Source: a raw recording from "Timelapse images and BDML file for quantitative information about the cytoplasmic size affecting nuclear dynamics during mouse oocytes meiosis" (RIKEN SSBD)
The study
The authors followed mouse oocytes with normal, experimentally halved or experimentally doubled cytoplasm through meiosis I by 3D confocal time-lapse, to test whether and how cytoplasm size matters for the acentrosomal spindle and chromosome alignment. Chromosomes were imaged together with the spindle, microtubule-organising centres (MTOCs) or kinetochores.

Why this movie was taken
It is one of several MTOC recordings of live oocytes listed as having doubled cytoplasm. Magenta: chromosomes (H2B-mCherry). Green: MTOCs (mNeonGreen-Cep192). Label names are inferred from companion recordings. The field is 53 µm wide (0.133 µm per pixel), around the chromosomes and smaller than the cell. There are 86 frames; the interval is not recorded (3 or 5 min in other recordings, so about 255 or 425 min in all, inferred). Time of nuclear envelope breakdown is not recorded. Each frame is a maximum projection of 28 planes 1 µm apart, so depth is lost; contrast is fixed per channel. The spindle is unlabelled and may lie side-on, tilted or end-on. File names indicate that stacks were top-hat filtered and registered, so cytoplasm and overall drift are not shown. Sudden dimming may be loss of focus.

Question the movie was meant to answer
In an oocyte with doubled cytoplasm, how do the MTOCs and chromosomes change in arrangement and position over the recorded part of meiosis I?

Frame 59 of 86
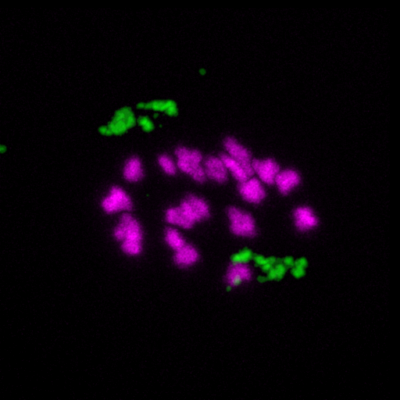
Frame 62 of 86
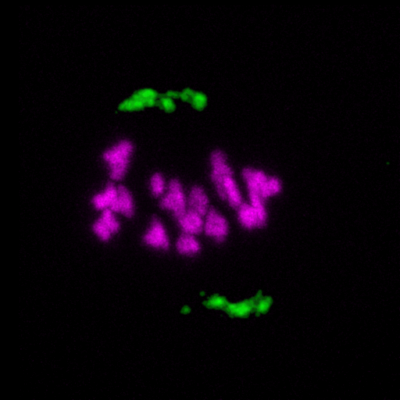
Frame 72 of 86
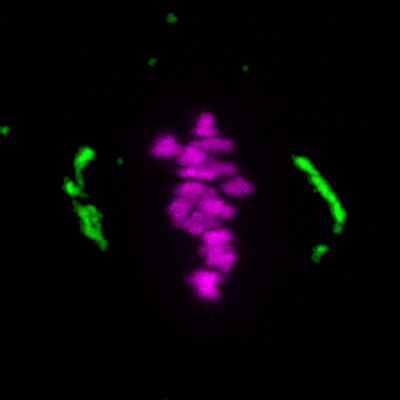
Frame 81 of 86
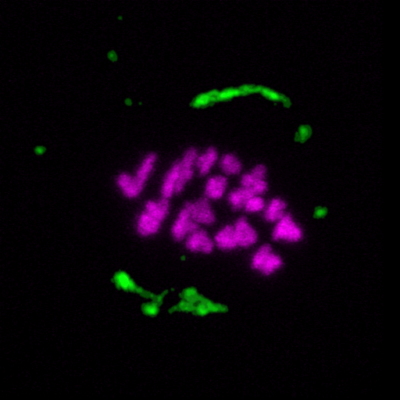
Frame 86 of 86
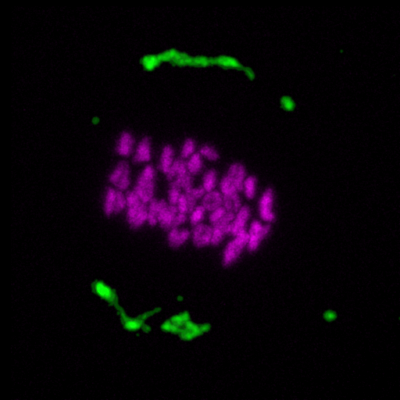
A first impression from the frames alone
Once the plate forms, the spindle turns about 140° in one direction, after turning slowly the other way. Seen: from frame 49 to about 64 the pole-to-pole axis turns roughly 40° one way. It then reverses and turns about 140° the other way by frame 81, including a step of about 25° between frames 71 and 72. Plate and poles turn together, and the axis steadies for the last frames before homologues part. The reversal near plate formation and the stop before anaphase were not drawn out in the notes. Inference: a completed bipolar spindle may respond as one rigid body to actin or cytoplasmic flow that a loose array does not follow, or may lack firm anchorage in a large cytoplasm. Turning of the whole oocyte can contribute.

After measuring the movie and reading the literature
Finished egg spindle swivels before chromosomes part
In one mouse egg cell given extra cytoplasm, the nearly finished division spindle and its chromosomes turned together by about 140 degrees and then settled shortly before the chromosomes separated, and a few specks in the surrounding cytoplasm suggest that part of this turn was the spindle's own and not the whole cell rolling.

A mouse oocyte in meiosis I builds a spindle without centrosomes, aligns its chromosomes and moves the spindle to the cell edge. One published account says that this spindle does not rotate in metaphase (PMC8077531). In this one oocyte with doubled cytoplasm, it turns.

What is seen: between frames 64 and 81 the line joining the MTOC poles turns 137° and the chromosome plate turns 152°, nearly always in one direction. Image matching gives 136° and 158°. Poles and plate stay roughly perpendicular. A step of 26-28° occurs between frames 71 and 72. The axis settles in frames 82-86, shortly before homologues part in the companion file.

The first reader's reversal is weaker. Before frame 64 the poles turn about 40° the other way, but the chromosomes turn less: poles start about 33° off the plate's normal and come into register with it.

Did the spindle turn, or the cell? The decisive test, against the cortex or many particles in 3D, cannot be run. Only two to four Cep192 dots per frame serve as markers, and an automatic matching test did not settle it: of 11 single-frame pairs, three favoured still dots, three favoured dots turning with the spindle and five were undecided. In frames 72-76 dots turn nearly as fast as the spindle. So part of the turn may be shared by cytoplasm or by the whole cell. Against whole-cell rolling as the full answer, two dots on different sides of the spindle keep their mutual direction (-1°) while the spindle turns 32-35° in frames 70-72, and four of four hand-linked dots lag behind: 36° or less against 79-114°. Some links are inferred. New dots at frame 72 suggest refocusing or a pause, which clouds that step's speed and makes linking less secure.

Projection could overstate the turn where the spindle tilts (pole distance dips at 78-81), but not easily where that distance is steady, frames 68-77. Registration is an unlikely source: edges are straight and the companion file shows the same angles.

It is not a clean repeat elsewhere: none of three other independent oocytes. L1 turns about 78° the opposite way while also tipping; the inferred normal-volume control also changes axis and tips; L13 is end-on. Nothing ties turning to large cytoplasm, and actin, flow or loose anchorage are untested.

The source paper could not be read; this oocyte is probably its Figure 3A. I found no printed measurement of such a turn, but related papers were read only in passages and one older paper was not open.

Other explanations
1. Whole oocyte rolling or stage rotation as main cause: about 20%. For: dots B, C, D turn 27-36° and sometimes at the spindle's rate; automatic test undecided overall. Against: 70-72 step, dot A, all 4 linked dots lag.
2. Registration added the rotation: about 2%. Rotating the image would carry the dots too; edges are straight; companion file agrees.
3. Tilt or 3D roll, so that a projected angle overstates the turn: about 10% as main cause. For: pole distance dips to about 27 µm at 78-81, plate broadens, pole shapes change at 71-72. Against: pole distance 30.5-32 µm in 68-77, through about 80°.
4. 71-72 is a pause or lost time point: about 35% for that step. For: two dots and extra MTOC signal appear at once at 72. The new dots also make linking there less certain. Does not change the total turn.
5. One rigid motion reversing at plate formation (first reader): about 20%. Poles coming into register with the plate fits better.

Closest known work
Nearest: PMC8077531 (opened, passages), which states that the mouse meiosis I spindle 'does not undergo oscillatory movements or rotation during metaphase' and migrates straight along its long axis. Same cell type and stage, opposite claim, untreated cytoplasm volume. Left as new: one doubled oocyte with a measured turn of about 140°, partly shown to be relative to cytoplasm.
PMC8448345 (opened, passages): spindle rotation in mouse oocytes, but in anaphase II against the cortex.
PMC6168559 (opened, passages): analysed only spindles that stayed horizontal and in one orientation through anaphase; no turn before anaphase in passages read.
PMC6959240 (opened, passages): models a rigid meiosis I spindle with actin-driven rotational term; no measured rotation in passages read.
PMC7125192 (opened, passages): actomyosin forces on the spindle; no rotation in passages read.
PMC3587830: tried, not in the open collection.

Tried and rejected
Figure3A_duplicate as a repeat (Figure3A_doubled): rejected, same oocyte. Automatic dot matching: run after the first draft, inconclusive overall, 3 still against 3 turning of 11 single-frame pairs. Blurred background as a cell edge: smooth gradient only, possibly illumination. L13 pole axis: end-on. EF-control dots: frames too sparse to link. Plate axis before about frame 53: plate too round.

